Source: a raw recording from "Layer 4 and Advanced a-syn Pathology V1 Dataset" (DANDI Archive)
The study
Alpha-synuclein preformed fibrils, which seed Lewy-like aggregates, were injected into mouse primary visual cortex (V1), and neuronal calcium was imaged there in vivo: 3-6 months later in Scnn1a-Cre:GCaMP8s mice, and at 11-13 months in Thy1-jRGECO1a mice.

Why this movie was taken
It is one of many runs collected to follow V1 activity after injection, and was not picked for its content. It shows live mouse 1004 at 6 months; the file does not say whether this mouse got fibrils or was a control. The run is labelled DG, read as drifting gratings; stimulus times are not stored. Two-photon imaging of GCaMP8s, mainly in layer 4 excitatory neurons; it brightens when they fire and does not label aggregates. Left: fluorescence, fixed contrast. Right: same field, dF/F against each pixel's 30th percentile in this clip, 0% (black) to +71% (white); falls below baseline show black, fine speckle is noise and embossed edges are tissue motion. Frames rigidly aligned (largest shift 4 px); bleaching not corrected. The 59.6 s excerpt has 150 frames, each averaging 4 raw frames taken at 10 Hz, so fast events are blurred. Spatial scale not recorded.

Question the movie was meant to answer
Which neurons in this field change their calcium signal during the run, when, and are the changes isolated or shared?

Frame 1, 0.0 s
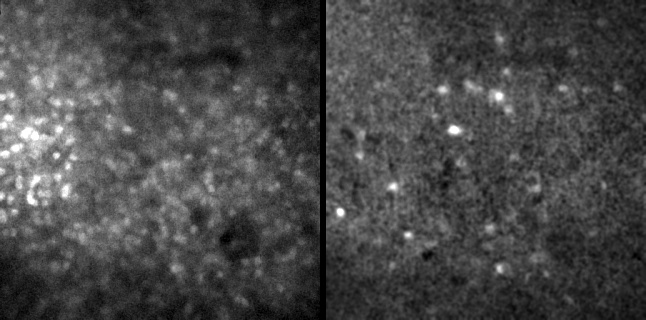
This is mouse V1, where layer 4 excitatory neurons receive visual input from the thalamus, along with dense input from their neighbours, and pass it mainly to layer 2/3. When one of these cells fires, calcium enters through voltage-gated channels and GCaMP8s brightens, then fades as calcium is pumped out. In healthy mouse V1, neurons prefer particular orientations and those preferences are intermixed, so a grating typically drives a scattered subset. The study asks whether seeded alpha-synuclein pathology alters such activity; here, neither this mouse's treatment nor the stimulus times are known.

The network starts in a sparse state: roughly ten somata stand clearly above their own baseline, separated by many quiet neighbours, with a loose group of several active together in the upper-middle part of the field. These cells must have fired in or shortly before this 0.4 s average, but one frame cannot say whether a grating or spontaneous activity drove them. The diffuse signal is itself about 25% above its baseline across the field. The densely packed bright cells at one edge share that rise, yet few of them stand out from it, so their brightness probably reflects more indicator, better focus or illumination, or steady calcium, rather than individual bursts. The unlabelled gaps are probably blood vessels, which exclude GCaMP and shadow tissue beneath them.

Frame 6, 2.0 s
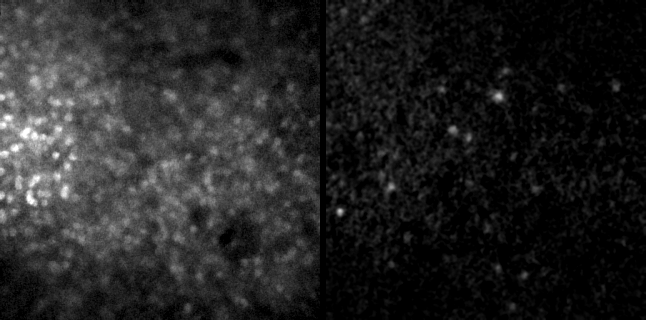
The field is settling out of a raised state, while the cells within it follow different time courses. Several of the first active neurons fade towards their surroundings over 2 s, consistent with firing slowing or stopping and calcium being cleared. One soma in the upper-middle group and one near the densely packed edge outlast them, probably through further spikes or a larger initial calcium load. A quiet cell beside the brightest early responder switches on by 0.8 s and is fading by 2.0 s; two lower-field cells also appear around 0.8 s. Recruitment is therefore staggered, even between neighbours.

The diffuse signal between somata also collapses, mainly from 1.2 to 2.0 s and first on the side away from the packed cells. Falling neuropil activity could explain this, but so could a change in focus or illumination, since the tissue blurs and shifts around 0.8 s.

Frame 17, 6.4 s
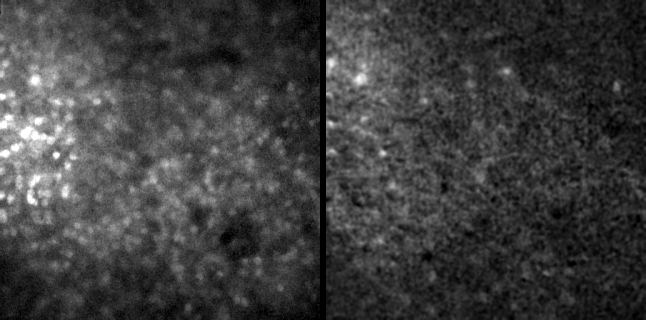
The active set turns over: the first responders return to baseline, and a different group then becomes active near the densely packed cells. The soma that outlasted its upper-middle neighbours is still raised at 2.8 s and at less than half its early strength by 4.0 s, while the bright one near the packed edge has faded by 2.8 s. Both falls fit calcium clearance after firing ends. From 4.4 s a neuron above the packed cells rises; it stays above its surroundings at 5.6 s and is stronger at 6.4 s, suggesting renewed or continued firing. A few nearby somata also stand out at 6.4 s, whereas a cell at the far side of the field stays modestly raised through most of the interval.

The diffuse signal rises at 2.8, 4.4 and 6.4 s with dips between, so the earlier fall was part of a fluctuation, not a lasting settling. Shared neuropil activity could cause this, but focus or brightness changes could too, especially with the tissue shifting at 6.4 s.

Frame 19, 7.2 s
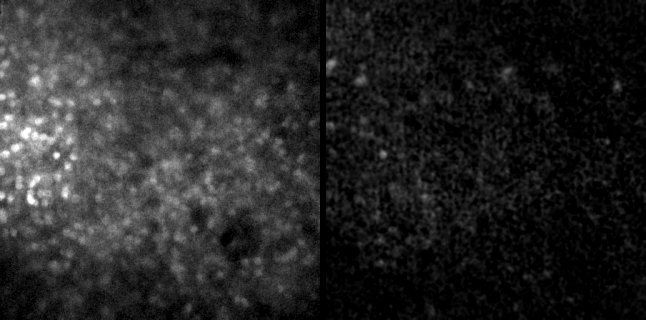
The shared rise subsides within 0.8 s, exposing a few neurons that stay active on their own schedules. The neuron above the packed cells fades through 6.8 and 7.2 s. Part of that drop belongs to the falling background, but its margin over its surroundings also shrinks, from about 33 to 21%, so its firing has probably slowed while calcium is cleared. Its neighbour at the field's edge holds up better and now roughly matches it. A small soma beside the packed cells, an upper-middle cell and the far-side cell also remain above their surroundings, probably through further spikes or slower clearance of a larger calcium load. No clear new responder appears.

The diffuse signal falls everywhere, from about 22 to 6% above baseline around the packed cells and from 15 to 2% on the far side. The packed side ends brighter because it started brighter, not because the far side lost more. The cells' outlines are not degraded by the drop, so ending neuropil activity is at least as likely as a focus change; either way, the background fall alone does not show population-wide silencing.

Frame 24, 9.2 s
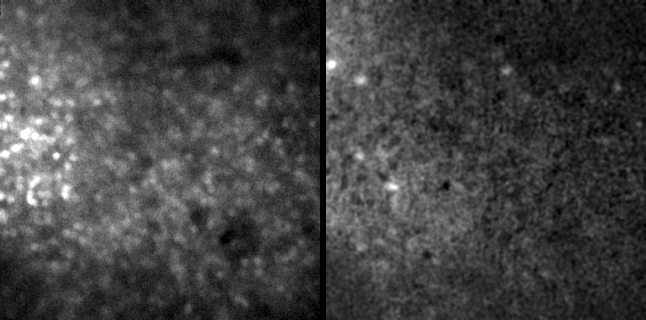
Activity returns around the packed group, then reaches cells within it. The neuron above the packed cells regains its margin over its surroundings by 7.6 s and holds it to 9.2 s; its apparent peak at 8.4 s rides on a brighter background. Its edge neighbour, which had weakened through 7.6 s, strengthens clearly at 8.4 s and further by 9.2 s. Clearance alone cannot reverse a decline, so both probably fired again and the earlier fade was a pause. By contrast, the far-side cell is fading into its surroundings, and a lower-field soma brightens only from 8.0 to 8.8 s.

A soma on the packed group's inner border, one of the cells active when the clip began, rebrightens at 8.8 s and is the stronger of two responders there at 9.2 s; the second is a neighbour that was faint at 8.8 s. Tissue edges nearby suggest movement may exaggerate these rises. The small soma beside them reappears only at 8.8 s.

The diffuse signal surges at 8.4 s, drops mainly on the far side at 8.8 s, then spreads widely at 9.2 s. Shared neuropil activity may contribute, but a few spots stay below baseline amid the rise, which might reflect cells shifting out of focus.

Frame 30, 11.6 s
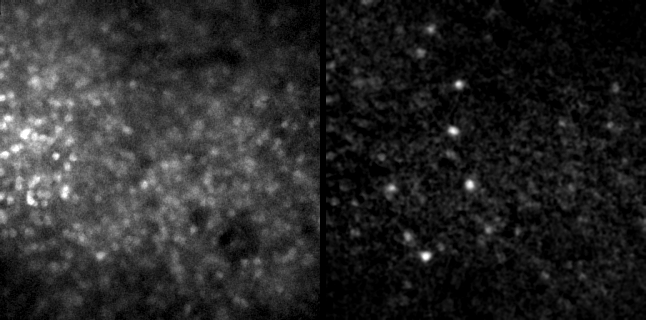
The network moves from scattered activity to a clear shared response. About seven neurons that were quiet or weak at 10.0 s turn on within two frames, in a loose band just beyond the packed group. The upper cell that is among the first at 10.4 s holds through 10.8 s and weakens by 11.2 s, while the lowest cell, barely visible at 10.4 s, is bright at 10.8 s and still among the strongest at 11.6 s. Common thalamic or local recurrent input, perhaps driven by a grating, could recruit them together, with firing duration and calcium load setting how long each lasts.

The diffuse signal surges with this onset, then collapses by 11.6 s, yet these somata still stand out, so background alone cannot explain them. Focus may exaggerate some rises: the lowest cell occupies a spot that was below baseline at 9.2 s.

The earlier responders fade out, including the cell above the packed group and its edge neighbour. The inner-border soma stays about 35–45% above its surroundings from 9.2 to 11.6 s while the background rises and falls around it, which supports genuine firing over a brief motion artefact.

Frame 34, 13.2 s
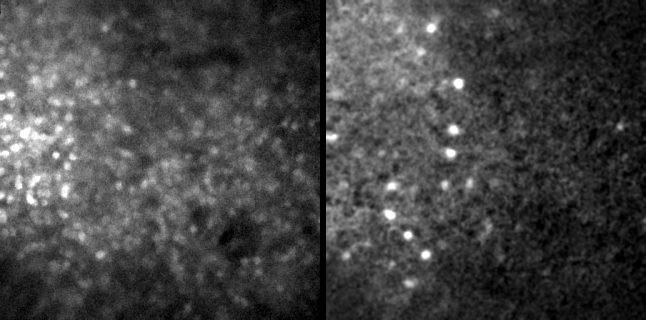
A second shared response recruits much of the same band again and extends it. Through 12.0 and 12.4 s most of its neurons dim with no strong new responder, only two faint far-side cells, as expected when firing slows and calcium is cleared. At 12.8 s several rebrighten at once and are stronger still at 13.2 s, most clearly the upper soma and the one near the top, so they have probably fired again. New members join within the same 0.8 s: a soma just below the band's middle pair, others lower down, and by 13.2 s one at the packed edge.

Not every band member follows. The cell on the far flank strengthens alone at 12.0 s and then keeps fading as its neighbours rise, and three others, including the inner-border soma, merely hold their margin over their surroundings. Shared input therefore seems to meet cell-specific tuning or adaptation, and background or focus alone would not pick out cells this way.

The diffuse signal climbs too, most on the packed side, and may inflate the somatic rises. Its surges have recurred roughly every 2 s, perhaps reflecting stimulus timing, a slow network rhythm or repeated movement.

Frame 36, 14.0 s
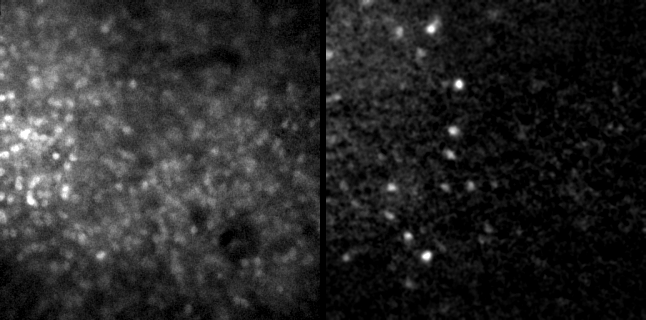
The second shared response breaks up as its neurons leave the active state at different rates. Most of the band holds through 13.6 s, but a soma at its lower packed side is already weakening while the background is still high, so its firing has probably slowed first. By 14.0 s it is faint, and the packed-edge recruit, dimmer at 13.6 s, is lost in its surroundings. The lower cell of the middle pair fades next, whereas the lowest strong cell, the band's upper soma and the one near the top stay bright, probably through continued spiking or a larger calcium load still being cleared.

The late recruits below the middle pair remain visible, and a small soma beside the top cell becomes clearer, so the active membership is still shifting.

The diffuse signal collapses between 13.6 and 14.0 s, from about 30 to 9% above baseline on the packed side and from 18 to 2% on the far side, which exaggerates the somatic dimming. Such a wide, abrupt drop could reflect neuropil input ending or a focus or illumination change, but the surviving somata show that firing did not simply stop everywhere.

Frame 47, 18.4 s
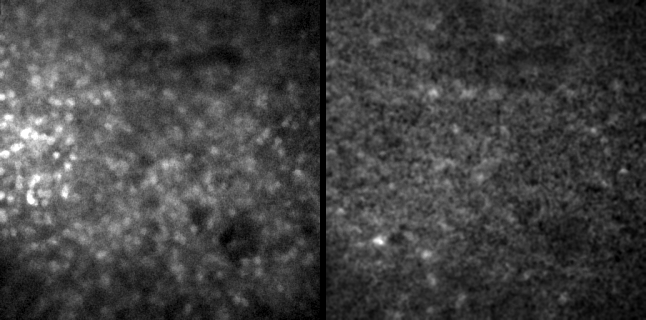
The second shared response winds down over about 3 s without a third one following. The band's neurons dim together from 14.4–14.8 s. The middle pair and lower recruits go first, while the lowest cell and the upper soma linger faintly to 17.6 s. GCaMP8s fluorescence in mouse V1 halves within about 0.7 s of a stimulus ending [PMC10060165], so this tail probably reflects waning spikes or a large calcium load.

The diffuse signal surges at 16.0 s and is high again at 18.4 s, yet the band does not rebrighten. This weakens my suggestion that these surges mark input shared with the band. Crescent edges and dark spots at 16.0 s hint at a small movement, but the pattern of cells is as clear at 18.4 s as before, so that rise is more likely diffuse neuropil signal than a loss of focus.

Activity instead becomes brief and scattered. Three far-side cells appear weakly at 16.8 s and fade. A packed-group soma brightens at 17.6 s, with a weaker neighbour, and is lost by 18.4 s. A bright lower-field spot then appears, but the dark patch beside it makes firing uncertain.

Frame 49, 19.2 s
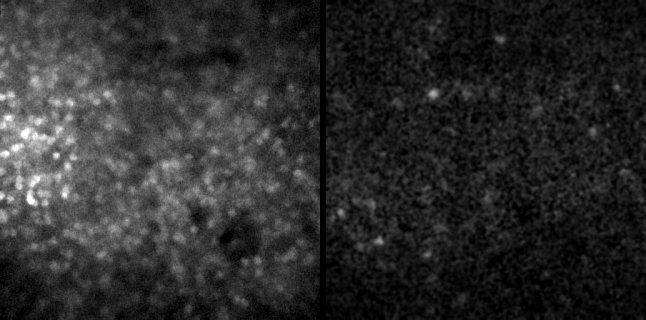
The network stays in its scattered mode: a handful of separated neurons carry the activity while the diffuse signal collapses over 0.8 s, and the band is not recruited again. A soma just beyond the upper inner side of the packed group strengthens at 18.8 s against the falling background and still stands out at 19.2 s, so it probably fired around 18.8 s. Two weaker neighbours in the same row fade with the background, so any input they shared had little lasting effect on them.

The lower-field spot remains at 18.8 s after the dark patch beside it has largely gone, then dims by 19.2 s. That makes real firing followed by calcium clearance more likely than I allowed, although movement probably exaggerated its onset. Near the packed edge, a small soma holds up against the drop and a fainter neighbour emerges, while a few far-side cells remain weakly visible. These modest signals may partly be uncovered by the lower background rather than newly evoked.

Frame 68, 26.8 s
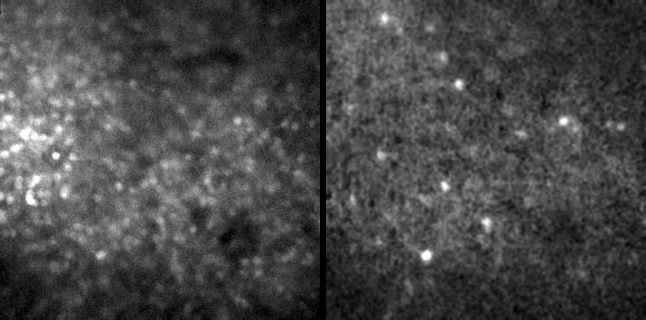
The network leaves its sparse state in waves that recruit a dispersed set of neurons, several of which stay active for seconds. A lower packed-group soma is bright at 20.4 s, when an upper one is beginning a weaker, longer response. At 20.8 s an upper-middle soma and a mid-field soma switch on together, and between 22.0 and 22.8 s at least four more join, from the packed edge into the lower field, the strongest below the packed group. A far-side neuron turns on abruptly at 22.8 s. Most of this lower set then weakens, while the upper-middle and far-side cells persist. A second wave follows at 24.8–25.6 s: three lower cells and another upper-middle soma brighten together. One of these, beyond the packed group's inner side, is already dimmer at 26.8 s, whereas the lowest cell is strengthening as a top-edge soma joins.

GCaMP8s clears too quickly for one brief burst to explain such long signals, so the persistent cells probably keep firing, perhaps through sustained visual drive or recurrent excitation.

Several somata stay raised with the diffuse signal near or below baseline at 23.2–24.4 s, so background cannot account for them. Sharp mottling in the packed group around 22.4 s marks a movement or focus change, leaving its smaller flickers uncertain.

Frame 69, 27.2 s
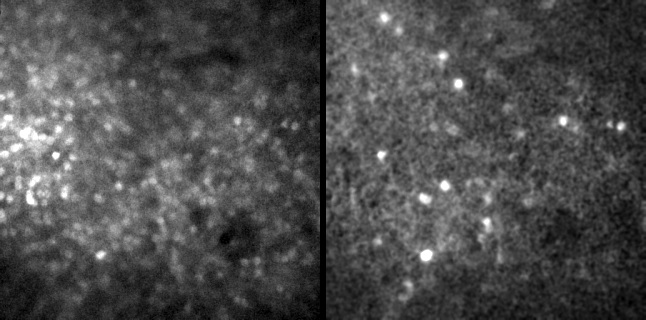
The dispersed set, which had been building in steps, now strengthens together: within 0.4 s several widely separated neurons brighten at once. The clearest recruit is a soma just beyond the packed group's inner side, barely a smudge at 26.8 s and now nearly as bright as its already active neighbour, which also strengthens. The lowest cell gains most of all, from about 70 to 110% above its surroundings. A packed-group soma, an upper-middle cell and a far-side pair rise too, and two weaker cells near the top emerge. GCaMP8s rises quickly enough for this to mark a near-synchronous burst, perhaps from shared thalamic or recurrent drive.

Not every active cell joins: the brighter far-side neuron and one lower cell gain little, so sustained firing in some cells overlaps with new firing in others.

The diffuse signal scarcely changes in this step, unlike at the earlier shared onset, so a background surge cannot explain this. The tissue is somewhat sharper, however, and better focus may exaggerate the smaller gains.

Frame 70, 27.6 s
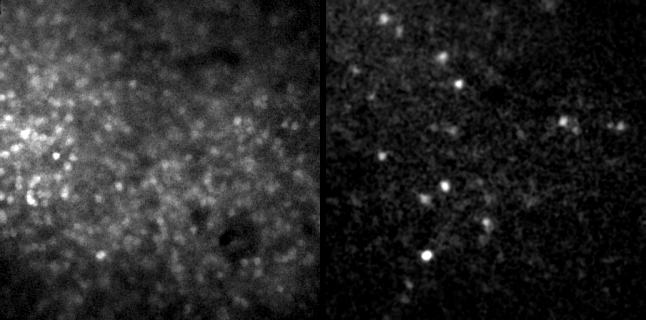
The diffuse signal collapses within 0.4 s, but most neurons of the burst outlast it, so what ends abruptly is the shared background rather than somatic firing. Most of the dispersed somata keep about three-quarters or more of their margin over their surroundings, so their calcium rises are not simply part of a bright background. The lowest cell, the lower upper-middle soma and the recruit's neighbour remain strongest, probably through continued spiking or a larger calcium load. The neuron just beyond the packed group's inner side, recruited at 27.2 s, has dimmed the most visibly, although much of that is background loss.

Both members of the far-side pair fade more than their surroundings, which fits firing having slowed and calcium being cleared, whereas the brighter far-side neuron holds up better. A weak lower soma in the packed group's flank disappears, so its firing is doubtful.

No clear new responder appears. The pattern of cells stays equally well defined, so this field-wide fall more likely reflects synchronous input ending in the neuropil than a focus or illumination change.

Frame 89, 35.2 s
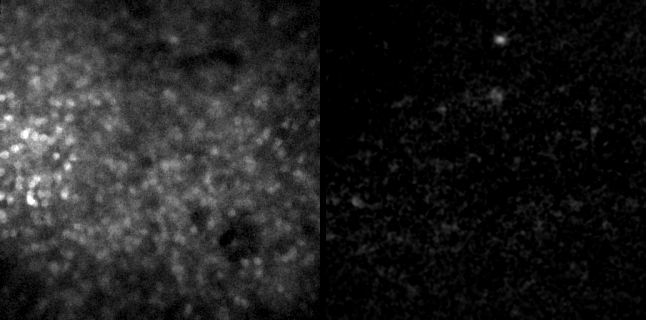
The dispersed assembly shuts down over about 4 s, and a much smaller set takes over. At 28.8 s the lowest cell, the neuron beyond the packed group's inner side, the lower upper-middle soma and the far-side cells still stand out, while the 27.2 s recruit and the top-edge soma have nearly vanished. By 31.2 s most of the assembly has gone and the lowest cell is faint, so the long-lived firing has probably ended and calcium is being cleared.

A soma beside the upper vessel-like gap becomes active by 31.2 s and is strongest at 35.2 s, joined from 32.8 s by a weaker, broader neighbour. Their persistence through the background fall at 34.0 s favours continued or repeated firing. Two other cells respond only briefly, one near 31.2 s and one near 32.8 s.

The diffuse signal is now lower on the packed side at 31.2 and 34.0 s, as it was at 16.0 s. Part of this is a slow decline there over tens of seconds, perhaps bleaching or drift, beneath the faster swings. The tissue is embossed at 32.8 s, but the cells are as well defined at 34.0 s as before, so uneven neuropil activity fits the faster swings better than tilt.

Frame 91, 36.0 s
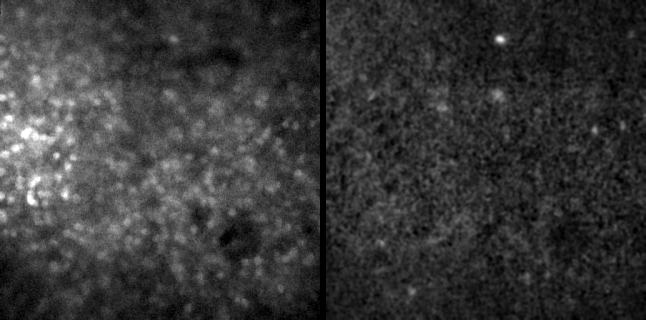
The network stays sparse: the same two neurons dominate, and no assembly re-forms even though the diffuse signal jumps across the field by 36.0 s. The soma beside the upper vessel-like gap dims slightly at 35.6 s and is brighter at 36.0 s, even relative to its surroundings. Having been active since about 31 s, it has probably kept firing or fired again. Its broader neighbour stays modestly raised throughout, consistent with weaker ongoing activity.

A few small spots become clearer at 36.0 s, including two far-side cells and one in the lower field. They may be starting to fire, but one frame amid a rising background is weak evidence. The packed-group spot seen at 35.2 s is lost as the tissue looks embossed at 35.6 s, so movement may explain it.

The background rise spans active and quiet regions alike. It follows that small movement, but the pattern of cells is no less sharply defined at 36.0 s than at 35.2 s, so widespread neuropil activity is at least as likely as a focus or brightness change.

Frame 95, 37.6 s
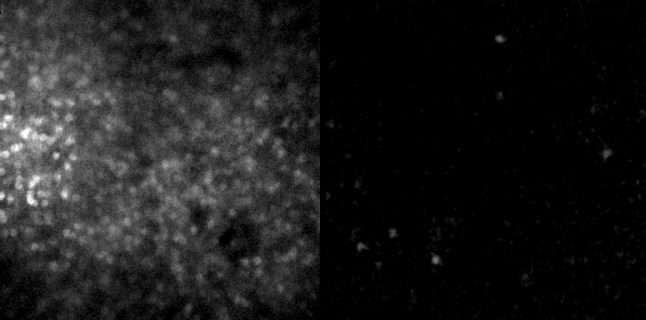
A small lower-field group switches on together while the sparse upper pair winds down. Three somata below and just inward of the packed group, inconspicuous at 36.0 s, are bright at 36.4 s as the diffuse signal falls, so background cannot explain their rise; shared input probably made them fire nearly together. They then diverge: the upper one fades steadily, whereas the innermost dims at 36.8 s and rebrightens at 37.2 s against a falling background, suggesting renewed firing. A far-side neuron joins later, faint at 36.8 s and strongest at 37.2 s.

The soma beside the upper vessel-like gap stays bright to 37.2 s, then weakens, and its broader neighbour shrinks to a faint spot, consistent with waning spikes and calcium clearance. The far-side and lower-field spots I flagged at 36.0 s mostly vanish, so they were not the start of sustained firing.

The diffuse signal collapses by 37.6 s, lingering longest on the packed side, and exaggerates the final dimming; neuropil silencing or a focus change could cause it.

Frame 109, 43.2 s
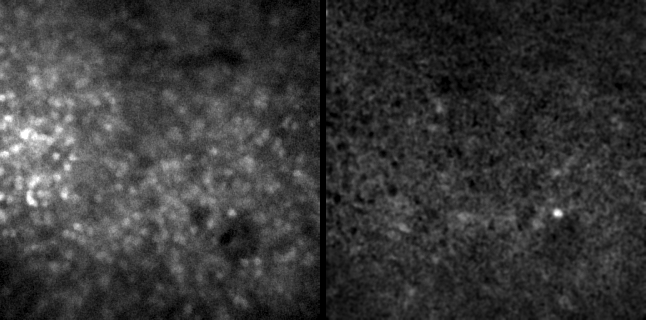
One neuron breaks from the sparse network with the strongest response of recent seconds. The soma at the rim of the lower vessel-like gap is inconspicuous at 40.0 s, but by 40.4 s it is bright enough to stand out in raw fluorescence. It peaks at 40.4–40.8 s, about 75% above its surroundings, and stays raised to 43.2 s, even through the background collapse at 42.4 s. GCaMP8s clears quickly, so it probably keeps firing, driven by a preferred stimulus or local excitation; abnormal calcium handling cannot be excluded. Its onset is not fully isolated: three or four far-side cells rise weakly in the same frame and mostly fade within a second or so, so shared input may have started it while only this cell kept responding.

A small upper-middle group is recruited more weakly. Two somata strengthen by 40.4 s and another joins by 41.2 s; three remain faintly visible at 42.4 s, so movement at 41.2 s does not explain them entirely.

The earlier sets wind down: the lower-field group is mostly faint by 39.6 s, while the soma beside the upper gap persists to 41.2 s and is nearly gone by 42.4 s, about 10 s after it became active. The background rebounds at 43.2 s without strengthening the upper-middle group.

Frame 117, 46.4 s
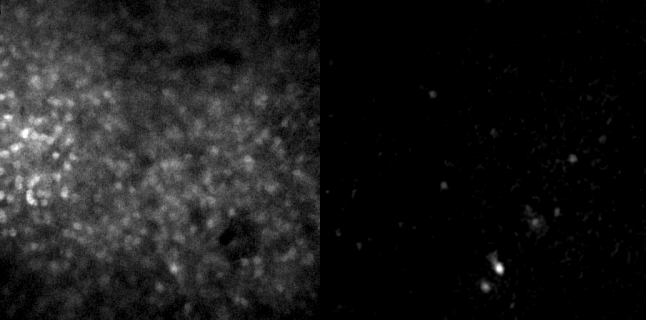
Activity passes from the rim neuron to a relay of scattered cells, ending in a local pair in the lower field. The rim neuron holds until 45.2 s and is faint by 46.0 s, so its roughly 5 s of firing has probably ended and calcium is being cleared.

At 43.6 s the soma just beyond the packed group's inner side, a strong member of the assembly near 25–28 s, rises again; it peaks near 44.8 s, when another below the packed group also brightens, and both fade by 46.0 s. A third, low in the field, is moderate at 43.6 s, strong from 44.0 to 45.2 s and weaker at 46.0 s. By then its neighbour, which switched on at 45.6 s, dominates, visible even in raw fluorescence; at 46.4 s the first partly recovers as the background falls, suggesting renewed firing. Shared local input could link the pair, though their peaks differ.

The diffuse signal collapses by 44.0 s, rebounds at 44.8 s, then collapses again by 46.4 s. Embossed tissue at 45.2–46.0 s implies movement, but cannot easily explain the pair's strong, lasting rise. A blurred patch inward of the rim neuron may be an out-of-focus cell or neuropil.

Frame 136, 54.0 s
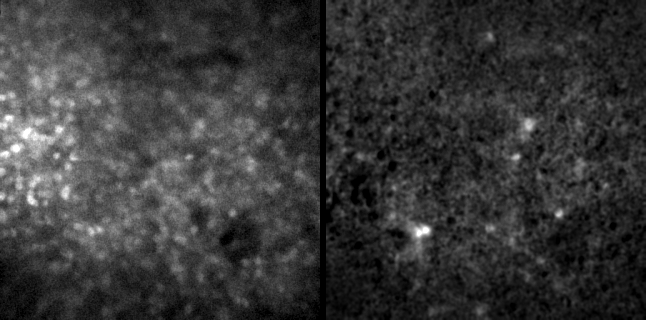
The network falls nearly quiet, then a dispersed set of neurons becomes active and its balance soon shifts. The lower-field pair outlasts the background collapse at 47.6 s but has weakened by 48.8 s, consistent with waning spikes and calcium clearance. A far-side cell also persists. The diffuse signal rises broadly at 50.4 s with little somatic response, another sign that it does not reliably track firing.

At 51.2 s five widely separated somata switch on together, strongest in that frame, and the rim neuron, silent for several seconds, joins at 51.6 s. They still stand out at 51.6 s as the background drops, so it cannot explain them; shared thalamic or recurrent input might. Most dim by 52.8 s, but by 54.0 s the rim neuron and an upper-middle cell recover, suggesting renewed firing, while the strongest responder keeps fading.

Below the packed group, one soma rebrightens and an adjacent neighbour joins it, both visible in raw fluorescence. Dark spots and higher background suggest a focus change, which may exaggerate this pair's rise but seems unlikely to create it.

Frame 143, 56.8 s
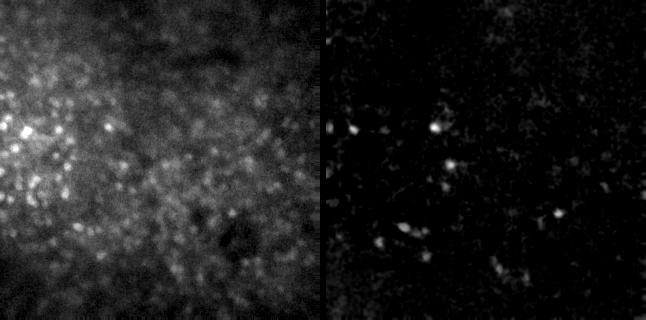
The network switches assemblies: the adjacent pair below the packed group winds down, and a new set lights up almost together. The pair survives the background collapse at 54.8 s but is dimmer by 55.2 s, as are two upper-middle cells, consistent with waning spikes and calcium clearance. By 56.0 s, roughly eight other somata are active, from just beyond the packed group's inner side down into the lower field. Shared thalamic or recurrent input probably recruited them.

Their time courses then split. Two lower cells are strongest at 56.0 s and fade, whereas the uppermost, visible even in raw fluorescence, and one below it strengthen by 56.4 s, suggesting later or longer firing. A cell flanking the old pair outlasts it and stands out at 56.8 s. The rim neuron, never fully quiet, rebrightens at 56.0 s.

Most persist as the background collapses at 56.8 s, so it did not create them. A packed-group responder is less certain, because dark spots beside it suggest movement.

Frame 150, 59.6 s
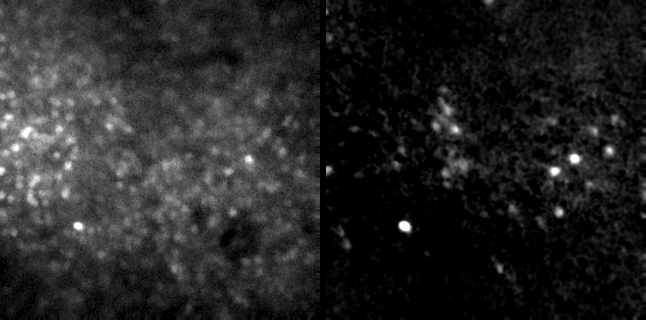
The network ends the clip with one neuron in a sustained response and a fresh group switching on at the far side. The soma flanking the old pair below the packed group strengthens sharply at 57.2 s, doubling to about 80% above its surroundings, and stays near 100% to 59.6 s through large background swings, so it probably keeps firing. Both members of the pair fade beside it, so this is a separate neighbour taking over rather than the pair continuing.

Most of the 56.0 s assembly dims by 57.6 s as calcium clears. The rim neuron, weaker then, rebrightens to 58.8 s despite a low background, suggesting renewed firing. Beside the fading uppermost cell, a neighbour that was active in the clip's first seconds and in the band appears again from 58.4 s amid hazier signal.

At 59.2 s at least three far-side somata, quiet or weak at 58.8 s, rise together, one visible in raw fluorescence. All three strengthen further as the background surge subsides at 59.6 s, favouring shared input. The cell pattern matches the rest of the clip least well from 58.8 s, most clearly in the packed group, so a shift of the imaged plane may contribute to the hazier rises. Across the clip, shared recruitment therefore coexists with cell-specific timing; its link to gratings or pathology remains untested.

